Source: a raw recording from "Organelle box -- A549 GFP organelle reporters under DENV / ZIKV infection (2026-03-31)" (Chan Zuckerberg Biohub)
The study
Live A549 human lung adenocarcinoma cells, each well carrying one GFP-tagged organelle marker, were filmed in two uninfected replicate wells and in wells given Dengue or Zika virus. The collection lets organelles and cell appearance be compared across these conditions over time.

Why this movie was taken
It is one of 17 uninfected control fields for this marker (wells A2 and B2); this one is from well A2. Left panel: GFP-TOMM20, marking the mitochondrial outer membrane, as the archive's maximum projection, which may not span the cells' whole depth. Right panel: label-free phase of the same field, one plane. Spinning-disk confocal, 0.352 µm per pixel. There are only 4 frames, at 0, 6, 12 and 18 h after the first frame, so cells can move, divide or detach unseen between frames. In the infected wells, filming began a few hours after virus was added; no virus is listed for this well. Fluorescence is reduced in size and shown with gamma 0.7 at fixed contrast; the brightest parts can saturate. Bleaching, drift and focus are not corrected. Fields of one well may overlap and are not independent replicates. Nobody chose this field for what it shows.

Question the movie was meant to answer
Without virus, do the mitochondrial marker's distribution and brightness, and the number, shape and arrangement of the cells, change over 18 h, and if so how?

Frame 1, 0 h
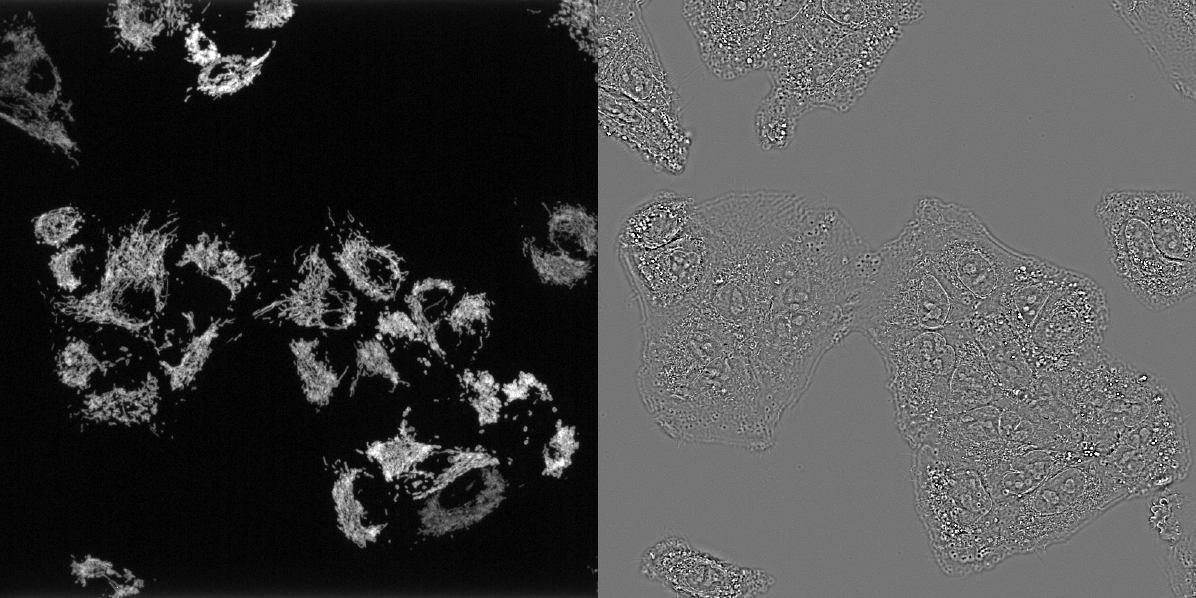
These A549 cells are lung carcinoma cells that keep epithelial habits: they adhere to one another, spread as flat islands and crawl into open space while they proliferate. TOMM20 is a receptor of the outer-membrane import machinery, so GFP-TOMM20 outlines each mitochondrion's shape and position but does not report membrane potential or respiration. In mammalian cells generally, fusion and fission set mitochondrial length, while motors on microtubules set placement. With no virus listed, this well shows how far growth, crowding and time alone alter these features, the baseline for judging Dengue or Zika effects.

At the start the culture is subconfluent and looks healthy, with cohesive islands of flat cells, nuclei with visible nucleoli, and much bare substrate. Two large islands are joined by a narrow bridge of cytoplasm. Mitochondria crowd around or to one side of the dark nuclei, and the broad, thin lamellae at the island edges hold few. Most cells contain dense tubular networks, some extending long filaments outward, probably along microtubules; others have compact clumps or scattered short pieces, so morphology already varies without infection. Brightness also differs between neighbours, probably reflecting tag expression and mitochondrial mass or depth within the projection. No cell is clearly rounded for mitosis.

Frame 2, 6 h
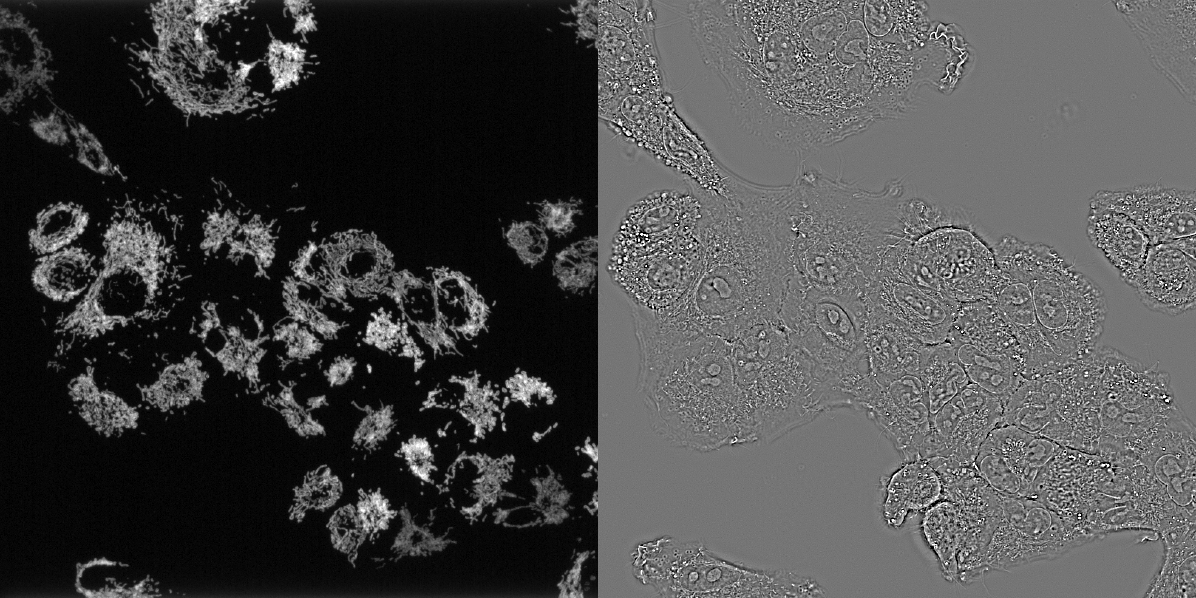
The two main islands have knitted into one sheet as cells spread, raising cell cover from about 55% to 66% of the field. Cells at the narrow bridge have moved into it, so nuclei and mitochondrial networks now occupy what was mostly thin cytoplasm. An elongated cell from above has extended down to touch or nearly touch the sheet, and the upper island has advanced with a broad lamella, probably driven by actin-based crawling and stabilised by new cell-cell adhesions.

Mitochondria have been repositioned with their cells and still surround or flank nuclei. In the joined region several networks look rounder and more compact. One bright cluster consists mainly of short, rounded pieces, while a neighbour keeps long tubules around its nucleus. A compact cluster lay in about the same place at 0 h, so this shows a difference between cells, in fission, fusion or shape, and not necessarily a change. TOMM20 signal per mitochondrial area stays within about 8% of its starting value.

More cells appear in the sheet, and the pair near the right edge is now a group of three; division or immigration could explain either. Two thick, sharply outlined neighbours at the lower margin, with dim thread-like mitochondria, may be recently divided. A large domed cell at the upper margin of the sheet has clumped nuclear texture without a clear outline, so it may be entering mitosis, though no dividing figure is visible.

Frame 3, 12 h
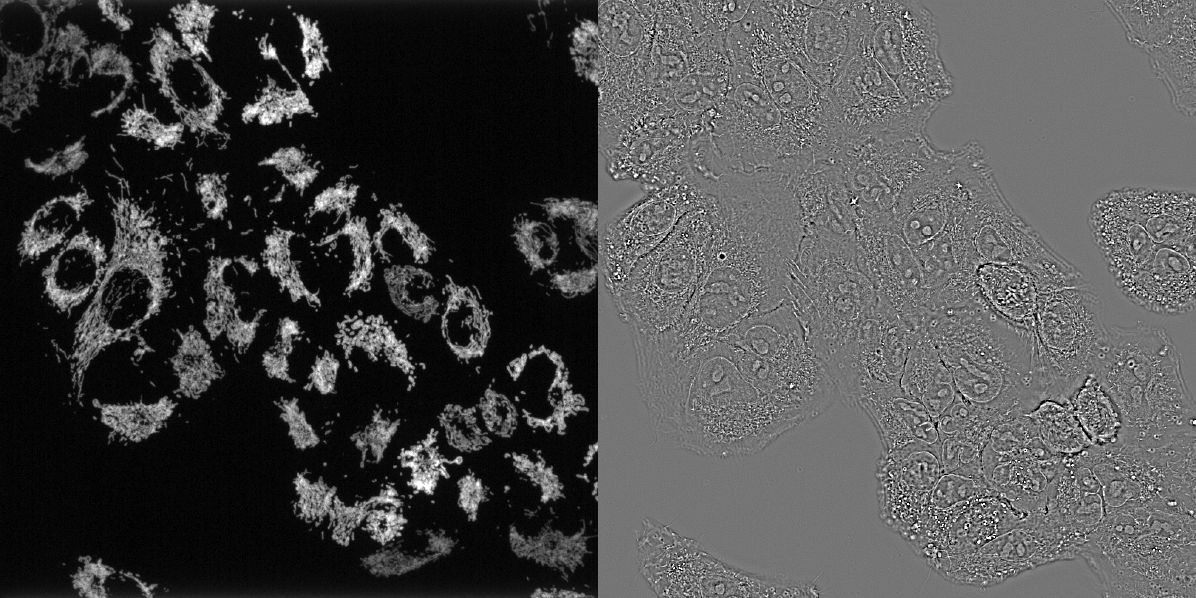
The upper island has now joined the central sheet, closing the bare gap between them and raising cell cover to about 75% of the field. Cells and broad lamellae fill that space, probably through crawling and spreading from both sides followed by new cell-cell adhesion. Nuclei are more numerous, so proliferation probably contributes, though immigration remains possible. Open substrate still flanks the sheet.

Two thick, sharply outlined neighbours in the lower sheet have small rings of thread-like mitochondria and may be recently divided daughters; no division was caught. Another thick cell, near the sheet's right margin, has clumped nuclear texture and may be near mitosis. All three look dimmer than the average cell, probably because thick cells extend beyond the projected depth, so dimness need not mean less TOMM20. The thick cells at the lower margin at 6 h are no longer distinct there, consistent with flattening after division, although they may have moved.

Many mitochondrial networks are compact crescents beside nuclei, a form already present at 0 h; crowding that narrows the cytoplasm could favour it. The large cell at left instead has its tubules drawn out along its long axis. The cell with short, rounded mitochondria remains attached, recognisable by a similar pattern of nucleoli, and its pieces are more dispersed, so fragmentation need not mean imminent death or infection. TOMM20 still shows no uniform brightness trend.

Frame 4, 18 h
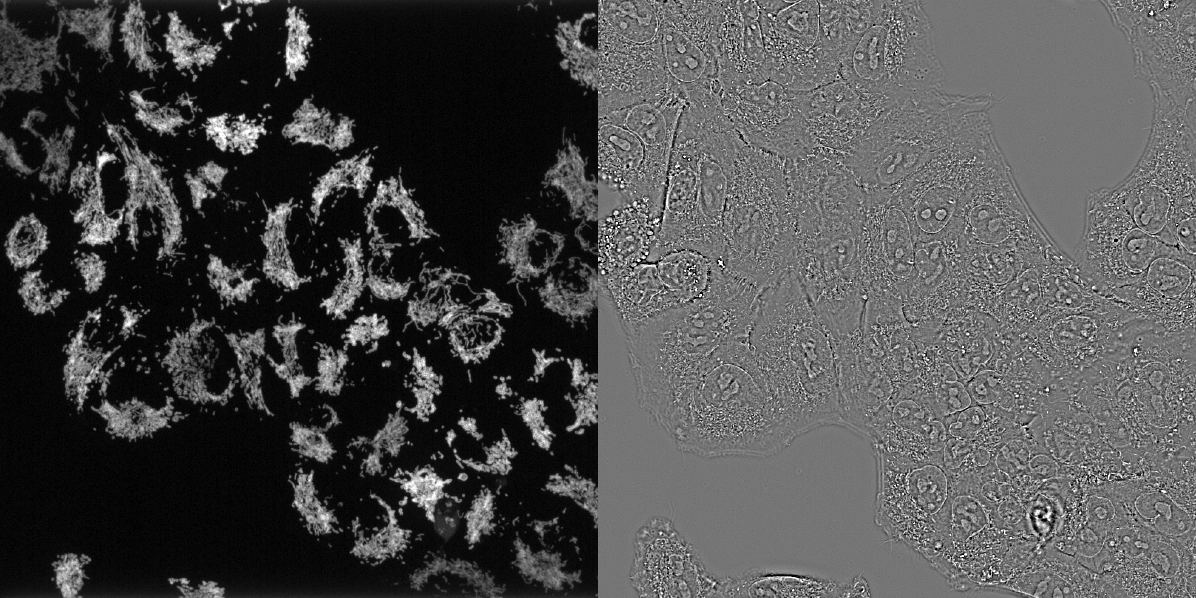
The sheet is becoming more continuous and crowded: cells now cover about 80% of the field, and roughly 60 nuclei can be counted against about 33 at 0 h. The group at right has joined both the central sheet and the cells at the upper-right corner. Its contact with the sheet is a sharp notch, while a smooth concave edge runs from the group to the corner cells, possibly under tension from a cortical actin cable. The lower-left lobe has also spread across part of the notch beside the lower sheet, leaving a second concave edge.

The thick neighbours of 12 h are no longer distinct, which fits post-mitotic flattening but does not prove division. At the left margin, where two granular cells lay, three compact mitochondrial networks now surround or flank nuclei, and two of these nuclei are closely apposed in thick, sharply outlined cytoplasm; a recent division is probable but was not seen.

Mitochondria follow these changes in cell shape. In the upper part of the broad left-hand cell's former territory, two narrow nuclei are now flanked by elongated networks; division or rearrangement could explain this. Compact crescents, long tubules and short pieces still coexist, with no clear overall shift in TOMM20 brightness.

One small, highly refractile body in the lower sheet has only dim, diffuse TOMM20 signal, so it is probably a dying cell, although a rounded cell partly outside the projection is possible. Uninfected cultures can therefore show crowding, varied mitochondria and perhaps isolated death.

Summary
A549 cells crawl, adhere and proliferate as epithelial sheets, and their mitochondria are carried along and reshaped by cell geometry, motors on microtubules, fusion and fission. At 0 h, flat islands were separated by bare substrate, with mitochondria gathered near nuclei and few in the thin edge lamellae. By 6 h, cells had filled the bridge between the two main islands, and an elongated cell from above had reached or nearly reached the sheet. By 12 h, the upper island had joined it and nuclei were more numerous. By 18 h, the right-hand group had connected to both the sheet and the corner cells, and one refractile, probably dying cell had appeared. Thick, sharply outlined neighbours at 6, 12 and 18 h may be recent daughters; they kept thread-like or compact mitochondria. Crescents, long tubules and short pieces coexisted as cells crowded. Spreading and crowding are visible directly; division is inferred, because six hours separate the frames and none was caught.

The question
The movie answers the question partly. Without virus, cell cover rose from about 55% to 66, 75 and 80% of the field, and nuclei counted by eye rose from about 33 to about 60, though division and immigration cannot be separated. Area per nucleus therefore fell by roughly a fifth. Separate islands became one sheet with open substrate still beside it. Mitochondria stayed mainly perinuclear and occupied about a quarter of the cell-covered area throughout. Compact crescents were present at 0 h and numerous later, but a shift in form could not be measured reliably. TOMM20 signal per mitochondrial area stayed within about 8% of its starting value, while total signal rose about 45%, in step with cell cover. Three other uninfected fields, one from this well and two from the second, also gained cover with little change in brightness. Saturation was rare, but bleaching, focus and a projection of uncertain depth limit these comparisons. This is one unselected field, and it cannot establish any virus effect.

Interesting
1. One cell with bright, short, rounded mitochondria remains attached from 6 to 12 h, and a similar pattern of nucleoli supports its identity. Fragmentation may be a tolerated state, reflecting high fission, mild stress or tag overexpression. Confidence is moderate in morphology and identity, low in cause. Filming every few minutes with a membrane-potential dye, and comparing endogenous TOMM20 staining, would test this.

2. Dim cells sit together at the upper-left corner in all frames, at about half the field's average brightness. Other uninfected fields are not dim in that region, so uneven illumination is an unlikely explanation. Related cells may inherit similar tag expression, although depth could contribute. Confidence is moderate in the difference, low in the cause. Lineage tracking and full-depth stacks would distinguish these.

3. The smooth concave edge at 18 h, between the right-hand group and the corner cells, may be held by a contractile actomyosin cable. In other epithelia, concave edges favour purse-string contraction and convex edges favour crawling (PMC12527913). Thin spreading cells under tension could look similar. Confidence is moderate for the shape and low for the mechanism. Actin and myosin imaging, laser cutting with recoil measurement, or blebbistatin would test it.

